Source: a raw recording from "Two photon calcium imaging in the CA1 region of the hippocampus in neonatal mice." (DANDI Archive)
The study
The authors image hippocampal CA1 by two-photon microscopy in awake, head-fixed mouse pups 5 to 12 days old, recording spontaneous movements in most sessions, to ask how pyramidal cell and interneuron activity relates to the pup's own movements and whether this changes with age.

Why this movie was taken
It samples spontaneous activity at postnatal day 11 in a wild-type (SWISS) pup, in the CA1 pyramidal cell layer. GCaMP6s (AAV1, synapsin promoter, injected into the ventricle at P0) is expressed in both pyramidal cells and interneurons, with no marker separating them. One grey panel shows fluorescence; brightening reports calcium rises in active neurons. No stimulus is given and no movement times are available. Excitation 920 nm. The clip runs 0 to 59.65 s (168 frames, about 0.36 s apart), an excerpt of a longer recording (raw frames 9295-9798 of 12500), with 3 raw frames averaged per frame, so faster changes are blurred. Pixels are nominally 1 µm after 2x enlargement. Motion-corrected by the authors, edges trimmed, lightly smoothed, fixed contrast, gamma 0.8; bleaching uncorrected. Body movements can shift the focal plane; the picture may be rotated or mirrored.

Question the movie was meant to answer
Does fluorescence change in the CA1 pyramidal layer during spontaneous behaviour, and if so where, when, and in how many cells together?

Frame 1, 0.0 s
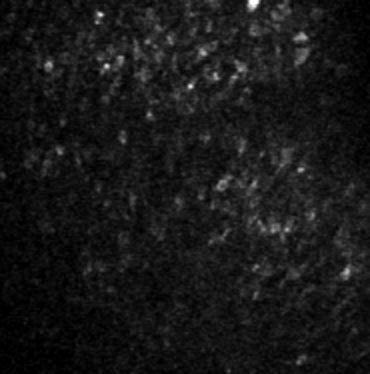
This is the CA1 pyramidal layer of an awake 11-day-old pup, where densely packed excitatory pyramidal cells are mixed with much sparser GABAergic interneurons. When a neuron fires, calcium enters through voltage-gated channels and binds GCaMP6s, which brightens within a few hundred milliseconds and fades over a second or more, so bursts register better than single spikes. In other work on neonatal rats, spontaneous twitches are thought to trigger hippocampal early sharp waves through somatosensory feedback, and stimulating the body surface can evoke them (PMC10217913). By about P11 in mice, CA1 enters a period of frequent network bursts that recruit pyramidal cells almost at random, although inhibition is already effective (PMC9762703). The recording asks whether cells here fire in groups, or one by one, during spontaneous behaviour; without a movement trace, no event can be tied to a movement.

At this moment the layer looks mostly quiet. Most somata are dim, and a few scattered cells stand out, including one very bright one at the edge of the field. Some, such as the cell near the centre, appear as rings, as expected when GCaMP fills the cytoplasm but is excluded from the nucleus. Labelled cells cluster in two bands with a darker zone between, probably because the plane cuts the curved layer obliquely or expression is uneven. One frame cannot separate firing cells from strongly expressing ones.

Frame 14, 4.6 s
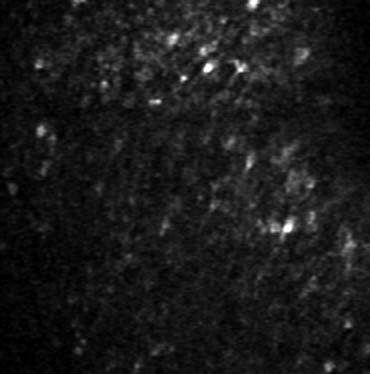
The layer first quietens, then activates a scattered group nearly together. Overall signal falls steadily to its low point at 3.2 s as calcium clears from cells that were moderately bright at first. Against that decline, around 2.1 s a large soma at the outer end of the upper band brightens sharply while its neighbours fade. It then dims over the next two seconds or so, the fast rise and slow decay expected of GCaMP6s after a burst. Between 3.9 and 4.6 s, roughly two to three dozen cells brighten, about ten of them strongly. They include a soma beside the branched cell, the branched cell itself, a cell in the lower-band row and others near the edges. Diffuse signal from dendrites and axons rises in all regions within the same few hundred milliseconds, so this is probably shared input reaching a sparse ensemble rather than a wave crossing the layer.

A shift in depth could contribute: the ring-shaped central cell disappears by about 2 s, and other profiles appear. However, the branched cell, with its process, and the large soma stay in place, so sideways movement alone does not explain the change. Whether these new signals decay like calcium transients will help decide.

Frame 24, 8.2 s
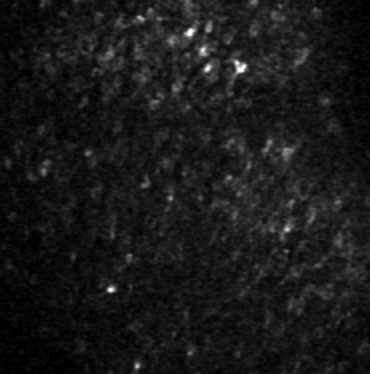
The layer returns from the shared activation to scattered, individual firing, reaching a low near 6.8 s before signal begins to climb again. Several members of the 4.6 s group lose their signal gradually: the bright soma in the lower-band row dims stepwise to 8.2 s, and the soma beside the branched cell stays bright to about 6.5 s and has roughly halved by 8.2 s. This graded decline, at different rates in different cells, fits calcium clearance after bursts of different lengths, and supports real activation for these cells.

Depth shift still contributes: between 5.7 and 6.4 s, a flattened profile at the inner edge of the upper band gives way to a ring, probably the same soma or a neighbour cut at another level. Some small profiles that vanish around then are therefore ambiguous.

Around 7.5 s, an upper-band soma and a small cell in the sparse region far below brighten together, with few others joining, so chance overlap is possible. The branched cell, which about doubled its signal by 5.4 s as the group fired, sags only slightly by 7.5 s and then holds. That fits continued firing better than strong baseline expression; its shape alone cannot identify it as an interneuron.

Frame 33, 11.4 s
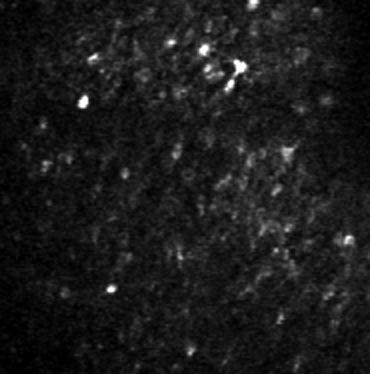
The layer recruits cells one after another over about three seconds, rather than in one shared burst as at 4.6 s. An upper-band soma near the branched cell brightens by 8.6 s. The most striking cell, at the band's inner edge, is faint at 9.3 s, intense by 10.0 s and still bright at 11.4 s, which probably reflects a strong or repeated burst, although clipping could hide early decay. Another upper-band soma follows by about 10.4 s, and one at the outer side of the lower band is bright by 11.4 s, while several small sparse-region cells join in between. Staggered onsets in separated cells suggest loosely coordinated or independent drive.

A compact body on the branched cell's process climbs over about a second, from 8.6 to 9.6 s, and then holds steady. That graded rise fits calcium entry in a second cell, or in part of the process, at least as well as a focal shift. Refocusing remains possible for a ring-shaped soma that emerges beside the branched cell by 8.9 s, and for the faint central ring, visible again by 11.4 s. The small cell in the sparse region dims, then rebrightens, so renewed firing and refocusing both remain possible.

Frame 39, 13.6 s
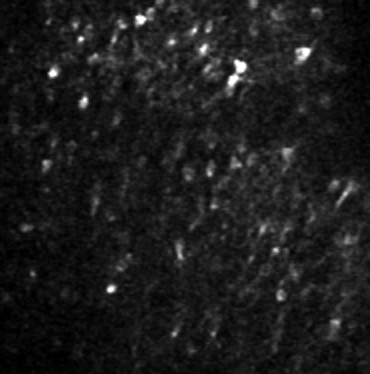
The layer produces a second loosely grouped activation that begins in the lower band and then draws in the upper band. From 11.4 to 12.5 s one lower-band set of somata after another brightens, along with an elongated profile, probably a dendrite or obliquely cut cell, that rises over about three steps. In the upper band, a soma at the outer edge begins to brighten by 12.9 s, and another toward the band's far end joins by 13.2 s with smaller neighbours. The large soma at the opposite end, the one that fired near 2 s, rises from faint to intense between 12.9 and 13.6 s. It shows a dark nucleus inside bright cytoplasm, which favours a real calcium rise. Upper-band onsets spread over about 0.7 s suggest shared input, with different burst timing in each cell. Meanwhile, the inner-edge soma that fired at about 10 s is fading, as expected during calcium clearance.

Depth shift remains a serious confound, because many profiles change together at 13.2 s. Near the branched cell, the compact body on its process starts to dim gradually while a second body, closer to the soma, brightens within one step. That could be two adjacent cells firing at different times, or one level replacing another.

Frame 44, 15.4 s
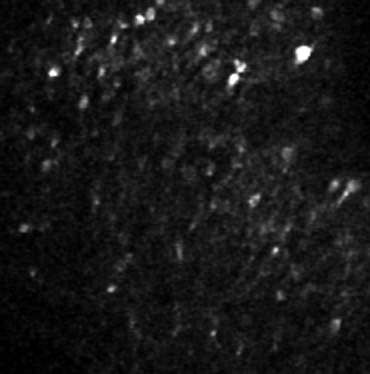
The layer winds down from the shared activation, while a few cells still start firing one at a time. The large upper-band soma intensifies by 13.9 s, losing its dark nuclear centre, and stays intense to 15.4 s. It probably fired a prolonged burst, with slow GCaMP6s decay, although clipping hides its true peak and any early decline. A lower-band soma appears at 14.3 s, brightens by 14.6 s and remains bright. A small upper-band cell follows at 14.6 to 15.0 s, so recruitment is staggered and sparse.

Meanwhile, the inner-edge soma, several lower-band somata and the small cell in the sparse region fade over one to two seconds, as calcium clearance would predict. The diffuse signal between somata weakens too, which may reflect declining activity in surrounding dendrites and axons, or a slight defocus. Many somata and elongated profiles hold their positions, so the plane looks steadier than before, but one of the branched cell's paired bodies shrinks into two lobes, which leaves refocusing possible there.

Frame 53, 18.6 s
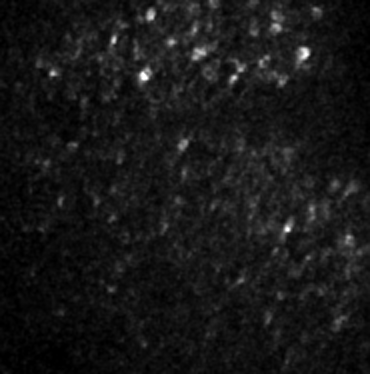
The layer recruits a third small group while cells from the previous activation recover. An upper-band soma starts alone, faint at 15.7 s and intense by 16.4 s. By 17.1 s roughly five separated cells have joined, including two upper-band somata, a small cell between the bands and a bright lower-band soma. The lower-band soma dims by 18.6 s, a fast rise and slower decline that fits a brief burst. Two more upper-band cells and one at the inner edge of the lower band follow between 17.9 and 18.6 s, so shared drive probably gives way to individual firing.

The large upper-band soma finally dims at 18.6 s, supporting a long transient rather than constant strong expression. The branched cell also fades gradually, perhaps by calcium clearance, but its outline changes too. The ring-shaped soma beside it persists, so any local depth shift is modest, although elongated lower-band profiles disappear around 17.1 s and refocusing may contribute there.

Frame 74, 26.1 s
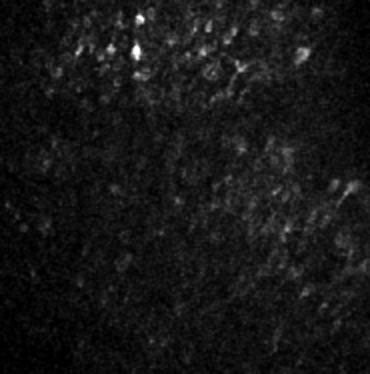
The layer goes from a lull, through a fourth loose group activation, to strong firing in a few cells. Early on, calcium clears from earlier participants: the upper-band soma that led the 17 s group fades by 21.1 s to a ring around its dark nucleus. Meanwhile a small lower-band cell fires alone, bright from 18.9 to 20.4 s and dimmer by 21.1 s. At 22.1 s roughly eight small upper-band profiles, several along the inner edge, are bright together, and most have faded by 23.6 s, which fits brief bursts under shared drive.

The large upper-band soma falls smoothly from 20.4 to 22.5 s and then climbs over three steps to 23.6 s, so calcium clearance followed by a fresh burst explains it better than a focal jump. At 23.9 s another upper-band soma brightens abruptly with several upper-band cells and one in the lower band. It becomes intense by 25.0 s and remains so at 26.1 s as an outer-edge neighbour joins, probably reflecting strong bursts. Refocusing could still explain part of the 22 s group, and the long processes now extending from the branched cell and a lower-band cell are more likely neurites entering the plane than newly active ones.

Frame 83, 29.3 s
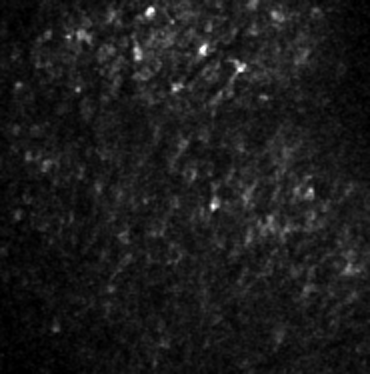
The layer passes through a brief lull into a fifth loosely grouped activation. The intense upper-band soma dims stepwise from 26.4 to 28.6 s, and the large soma at the band's far end fades too, as calcium clearance predicts. At 28.2 s an upper-band soma near the ring-shaped cell brightens while a lower-band soma begins to appear. Both are bright by 28.6 s, and this paired onset in the two bands fits shared input, though chance overlap is possible.

By 29.3 s further cells have brightened in both bands and the sparse region, and the signal between somata is stronger. This probably reflects wider recruitment, including of dendrites and axons. Depth shift is also likely at this last step: the fading soma becomes elongated, many neighbours change outline and a short process appears between the bands. The 28.2 to 28.6 s onsets are more secure, because the ring and branched cell hold steady then. The branched cell brightened at 26.4 s and stays bright, so its sustained signal remains unexplained.

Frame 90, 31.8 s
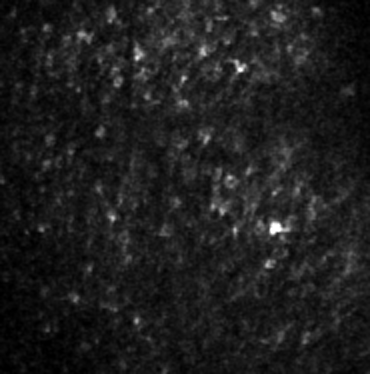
The layer winds down from the fifth activation, then enters a sixth that starts in all regions within a few hundred milliseconds, with one strongly firing lower-band cell at its front. The lower-band soma that was active at 29.3 s dims gradually to 31.1 s, and two bright upper-band somata fade alongside it, as calcium clearance predicts. A lower-band neighbour brightens alone at 30.0 s and declines within about a second, which fits a brief burst.

At 31.4 s another lower-band soma, inconspicuous 0.36 s earlier, becomes intense, probably from a strong burst; the short extension beside it could be a proximal dendrite or an adjacent cell. About ten cells in both bands brighten at the same step, and by 31.8 s roughly two dozen have joined, including many in the sparse region. The diffuse signal between somata, largely from dendrites and axons, rises in both bands and the sparse region together, so shared drive is likely.

Depth shift remains an alternative for the weaker recruits, because the branched cell's long process disappears while a new ring-shaped soma emerges in the lower band. The intense cell's brightness makes refocusing alone less likely there.

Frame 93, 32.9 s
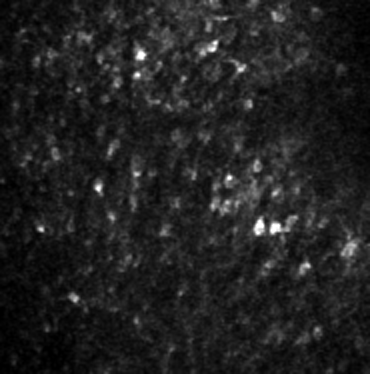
The sixth activation swells across the whole field over about a second, with cells joining in sequence and few dropping out. By 32.9 s nearly sixty somata and profiles are brighter than before it began, in both bands and the sparse region, and the diffuse signal between them keeps rising, probably from active dendrites and axons. The intense lower-band soma stays bright, as expected for a strong burst and slow GCaMP6s decay. Its immediate neighbour climbs from a faint ring at 31.8 s to intense by 32.9 s. Because both cells hold position, this stepwise rise is probably real calcium entry, and the pair may share input. Another lower-band soma and many sparse-region cells brighten by 32.1 s and mostly persist, while an upper-band soma intensifies through 32.5 s. Shared drive with staggered firing therefore looks more likely than a single synchronous volley.

At 32.9 s another upper-band soma brightens, and a large soma with fine processes emerges at the lower band's far end, where only diffuse signal was visible before. Firing could reveal it, but refocusing is equally plausible: the branched cell's curved process has lengthened while its body dimmed, and other outlines change too.

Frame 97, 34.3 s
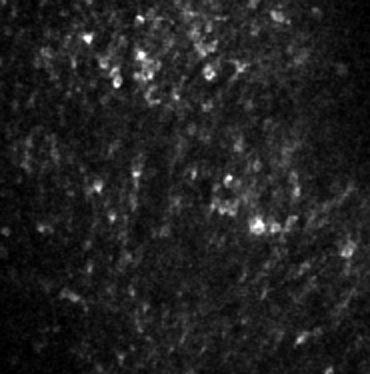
The sixth activation reaches its height near 33.6 s, when about seventy somata and profiles across both bands and the sparse region are brighter than before it began, and then starts to wane. New recruits now come increasingly from the upper band, while many lower-band cells stay active. An upper-band soma that was faint at 32.9 s is intense by 33.2 s, and its dark nucleus then shows inside bright cytoplasm. The soma beside the branched cell rises from a dim disc through 33.2 s to a bright, uneven ring by 33.6 s. Because it was already in view, this graded rise favours calcium entry. An outer-edge soma follows between 33.6 and 33.9 s, and another by 34.3 s, so shared drive with staggered firing remains plausible.

In the lower band, one cell of the bright pair dims stepwise, as clearance predicts, while its partner stays bright and broadens at 34.3 s, perhaps because an adjacent cell joins or the focus shifts. The tissue probably moves slightly at 33.6 s, when upper-band outlines change more than at any other step so far. Refocusing probably explains some changes: a lower-band soma fades within one step at 33.2 s as oblique, neurite-like streaks appear, and a flattened upper-band profile opens into a crescent by 33.6 s.

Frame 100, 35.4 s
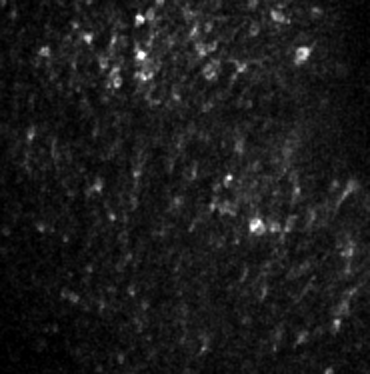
The layer winds down from the sixth activation while one upper-band soma starts a strong response of its own. This cell, beyond the branched cell toward the band's end, is only a diffuse patch at 34.3 s. It brightens at each step to 35.4 s, when bright cytoplasm surrounds a dark nucleus and a short process shows at its edge. The branched cell keeps its position and main branches, so calcium building up over repeated spikes is more likely than refocusing alone. A second upper-band soma, at the opposite end, brightens by 34.6 s and stays bright, so recruitment remains sparse and staggered.

Elsewhere, the ring-shaped soma beside the branched cell dims gradually, as does an outer-edge soma, and the signal between somata weakens, fitting calcium clearance and less active neurites. The intense lower-band cell persists, probably through continued firing or slow decay. A tapered cell with a process sharpens at the lower band's far end, where diffuse streaks lay before, so a modest local focus shift probably contributes there.

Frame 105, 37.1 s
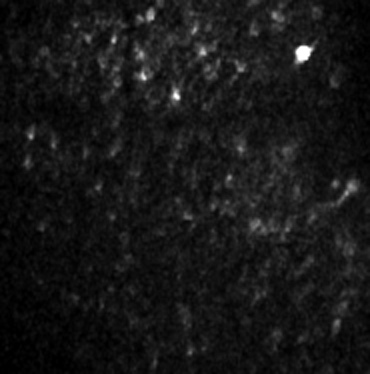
The layer quietens as calcium clears from most participants in the sixth activation, while two upper-band cells keep firing or hold strong signals. The soma beyond the branched cell climbs further, and by 36.4 s its dark nucleus is lost in uniform brightness that lasts to 37.1 s. Because its position and short process stay fixed, the stepwise rise probably reflects calcium accumulating over a prolonged burst. Clipping and light from cytoplasm above and below could hide the nucleus, so nuclear calcium entry need not be invoked. A small inner-edge cell, faint at 35.4 s, is bright within one step and stays so, consistent with a sharper burst onset.

The intense lower-band cell dims at each step to a faint patch, and several upper-band somata and a small lower-band cell fade too. These graded declines, at fixed positions, fit clearance after firing stops. The tapered cell's process lengthens at 37.1 s as the branched cell's arms shorten, so a slight refocus probably contributes.

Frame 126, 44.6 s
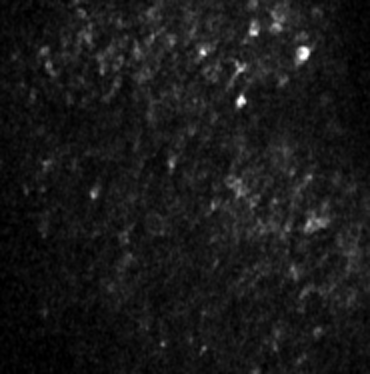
The layer falls into a near-complete lull by about 40 s, then resumes with a compact lower-band activation and the start of a broader one. The intense soma beyond the branched cell dims over about four seconds to a faint ring at 42.1 s, as calcium clears after prolonged firing. It is intense again by 43.6 s, while the branched cell and the ring-shaped soma beside it hold position, so a second burst is more likely than refocusing. Its outer neighbour fires at 40.4 s, while the first soma is declining, and is fading by 42.1 s, so the two cells need not share timing.

From 41.4 s about five neighbouring lower-band somata, inconspicuous at 40.7 s, become bright together, some with dark nuclei. Most dim by 43.6 s, fitting brief bursts under shared local drive. The tapered cell fades over the same steps, which could be its own calcium clearance, but lower-band outlines change sharply at 41.4 s, so a depth shift may have helped reveal the group. At 44.6 s an inner-edge upper-band soma, faint until then, fires strongly within one step. About ten other cells in both bands and the sparse region begin to brighten with it, so it probably joins a new shared activation.

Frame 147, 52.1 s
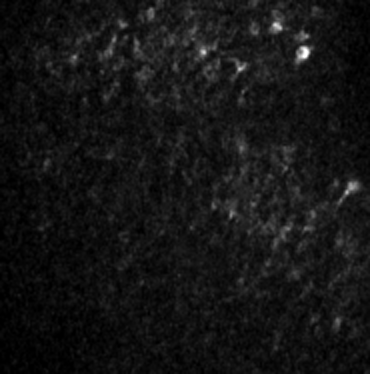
The layer passes through two more loose activations, first in both bands and then mainly in the upper one, before quietening by 52.1 s. Between 45.0 and 45.7 s some forty cells brighten in both bands and the sparse region, and the diffuse signal rises everywhere. Most are dimmer by 47.1 s, when another lower-band cell is bright, so shared drive with staggered bursts remains likely. The inner-edge soma stays intense to about 46.8 s and then fades over some three seconds, as calcium clearance predicts.

Around 48.6 to 49.6 s, several separated upper-band somata become bright, and most decline by 52.1 s. The strongest is an outer-edge soma nearer the middle of the band, which stays intense for over two seconds. The soma beyond the branched cell dims, then brightens again by 50.7 s, its dark nucleus visible by 52.1 s, so it probably fires another burst. Its immediate outer neighbour stays dim until it begins to brighten at 52.1 s, so the pair again has separate timing.

The tapered cell and its process brighten over several steps by 48.6 s as the branched cell's long arm shortens, so renewed firing and refocusing are both possible. An elongated lower-band profile brightens by 49.6 s while the tapered cell holds steady, making local calcium entry plausible there.

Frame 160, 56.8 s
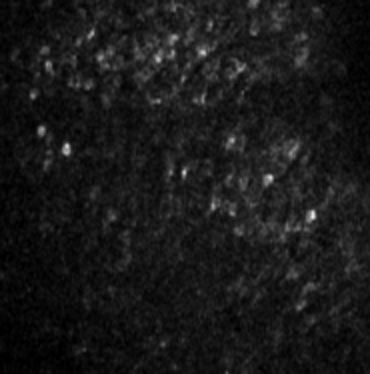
The layer climbs out of its lull through staggered single-cell firing into broad but loose recruitment of both bands. The soma beyond the branched cell dims while its outer neighbour becomes intense by 52.5 s, stays so for about a second and a half and then fades, so the pair again fires at different times. In the lower band, a V-shaped soma appears at 53.6 s, peaks near 54.3 s and fades over about two seconds, as calcium clearance predicts. Another lower-band soma is intense within one step at 54.3 s and declines slowly from 55.0 s, still visible at 56.8 s, fitting a stronger burst.

By 55.4 s a number of small upper-band cells are bright, and more join at 56.4 s. Two cells in the sparse region join by 56.1 s, and several lower-band somata by 56.8 s. Onsets spread over more than a second suggest a slow rise in shared drive rather than one synchronous volley.

The tapered cell fades smoothly over about three seconds to 55.4 s, as clearance would produce, although its process also blurs. A rounded profile joins the branched cell's body by 56.1 s, which may be refocusing or a neighbour becoming active. The branched cell's stable position makes the V-shaped cell's graded decline more secure than the weakest late recruits.

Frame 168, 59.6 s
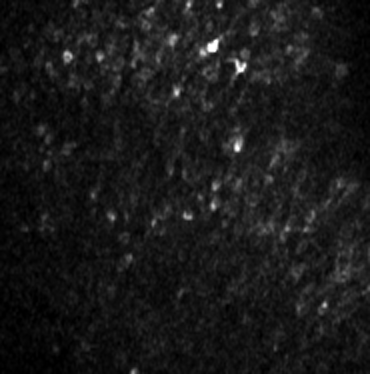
The layer rises to a broad activation of both bands near 57.5 to 57.9 s, then narrows to a small, strong upper-band group as the clip ends. From 57.1 s cells brighten in both bands and the sparse region, and by 57.9 s about forty are brighter than at 56.5 s, while diffuse signal in every region rises and peaks together. The large number of partners and the shared timing favour common drive. An inner-edge lower-band soma becomes intense by 57.9 s and stays bright to the end. The earlier pair of sparse-region cells fades over about two seconds, and most of the 57 s recruits dim by 58.6 s, as calcium clearance predicts.

Between 58.6 and 59.3 s, an upper-band soma becomes the brightest cell in view, the nearby branched cell brightens sharply, and a ring-shaped soma and an inner-edge soma join. Shared input probably contributes, though most neighbours stay dim. The branched cell keeps its outline and the rounded body beside it persists, so its signal probably reflects calcium entry rather than strong baseline expression. Refocusing still matters: that rounded body sharpened by 57.9 s.

Overall, activity alternates between single cells and field-wide but loosely timed group activations; its relation to movement is untested.

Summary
CA1 pyramidal cells and interneurons share synaptic input. When they fire, calcium entry brightens GCaMP6s within a few hundred milliseconds, and clearance dims it over a second or more. In this P11 pup the layer alternated between lulls (about 3, 40 and 52 s), scattered single-cell firing and loosely grouped activations. Some two to three dozen cells brightened at 3.9–4.6 s, and further groups appeared near 12–13, 17, 22 and 28–29 s. The largest began at 31.4 s and peaked near 33.6 s, when about seventy cells and profiles in both bands and the sparse region had brightened; signal then fell for over four seconds. A compact group of about five neighbouring lower-band somata fired from 41.4 s. Broad activations of about forty cells followed near 45 and 57.5 s, with a smaller upper-band one near 49 s and another ending the clip. Within each activation individual onsets were staggered, so shared drive with variable burst timing is likely. Depth shifts probably changed which cells were in view at several of these moments.

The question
The movie answers this largely. Fluorescence clearly changes in both bands and in the sparse region, in anything from one cell to several dozen together. In the larger activations the diffuse signal rises in all three regions within about 0.4 s, so the drive reaches the whole field nearly at once and no wave is seen crossing it, while only some somata respond strongly. In other P11 mice, CA1 network bursts likewise recruit pyramidal cells almost at random (PMC9762703). The strongest evidence comes from cells that held position while rising and fading: the large upper-band soma (34.6–42 s, intense at 37.1 s) and the lower-band pair (31.4–37 s). Exact group sizes are uncertain, because outlines also change at several activations, as around 4, 13, 31, 34 and 41 s. Without movement times, the clip cannot say whether any event accompanied a movement.

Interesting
1. One upper-band soma fires repeatedly (about 2, 13, 23, 35, 43 and 50 s), twice staying near its maximum for three seconds or more. Its outer neighbour fires strongly only at about 40 and 52 s, both times as the first is declining. It could be an unusually excitable pyramidal cell or an interneuron. I am fairly sure of the responses, but not of the identity. Interneuron-specific labelling and cell-attached recording would test this.

2. The branched cell returns to a low level in the lulls and brightens repeatedly (about 4–5, 27, 45 and 59 s), holding its signal to 14 s after the first of these. Repeated, sometimes prolonged firing therefore explains it better than constant strong expression. It dims as the largest activation peaks, although a small tissue shift occurs then. Its shape hints at an interneuron, with low confidence. A depth stack, a calcium-insensitive reference marker and GAD67 reporter labelling would help.

3. Image structure often changes as group activations begin. Movements might both displace the tissue and drive the cells through sensory feedback, or new firing alone might alter the picture, or refocusing might imitate recruitment. The slow, field-wide decay of signal after 34 s argues that the largest activation was mostly real calcium. Motion-correction traces, movement recordings and volumetric imaging with a reference marker could separate these.

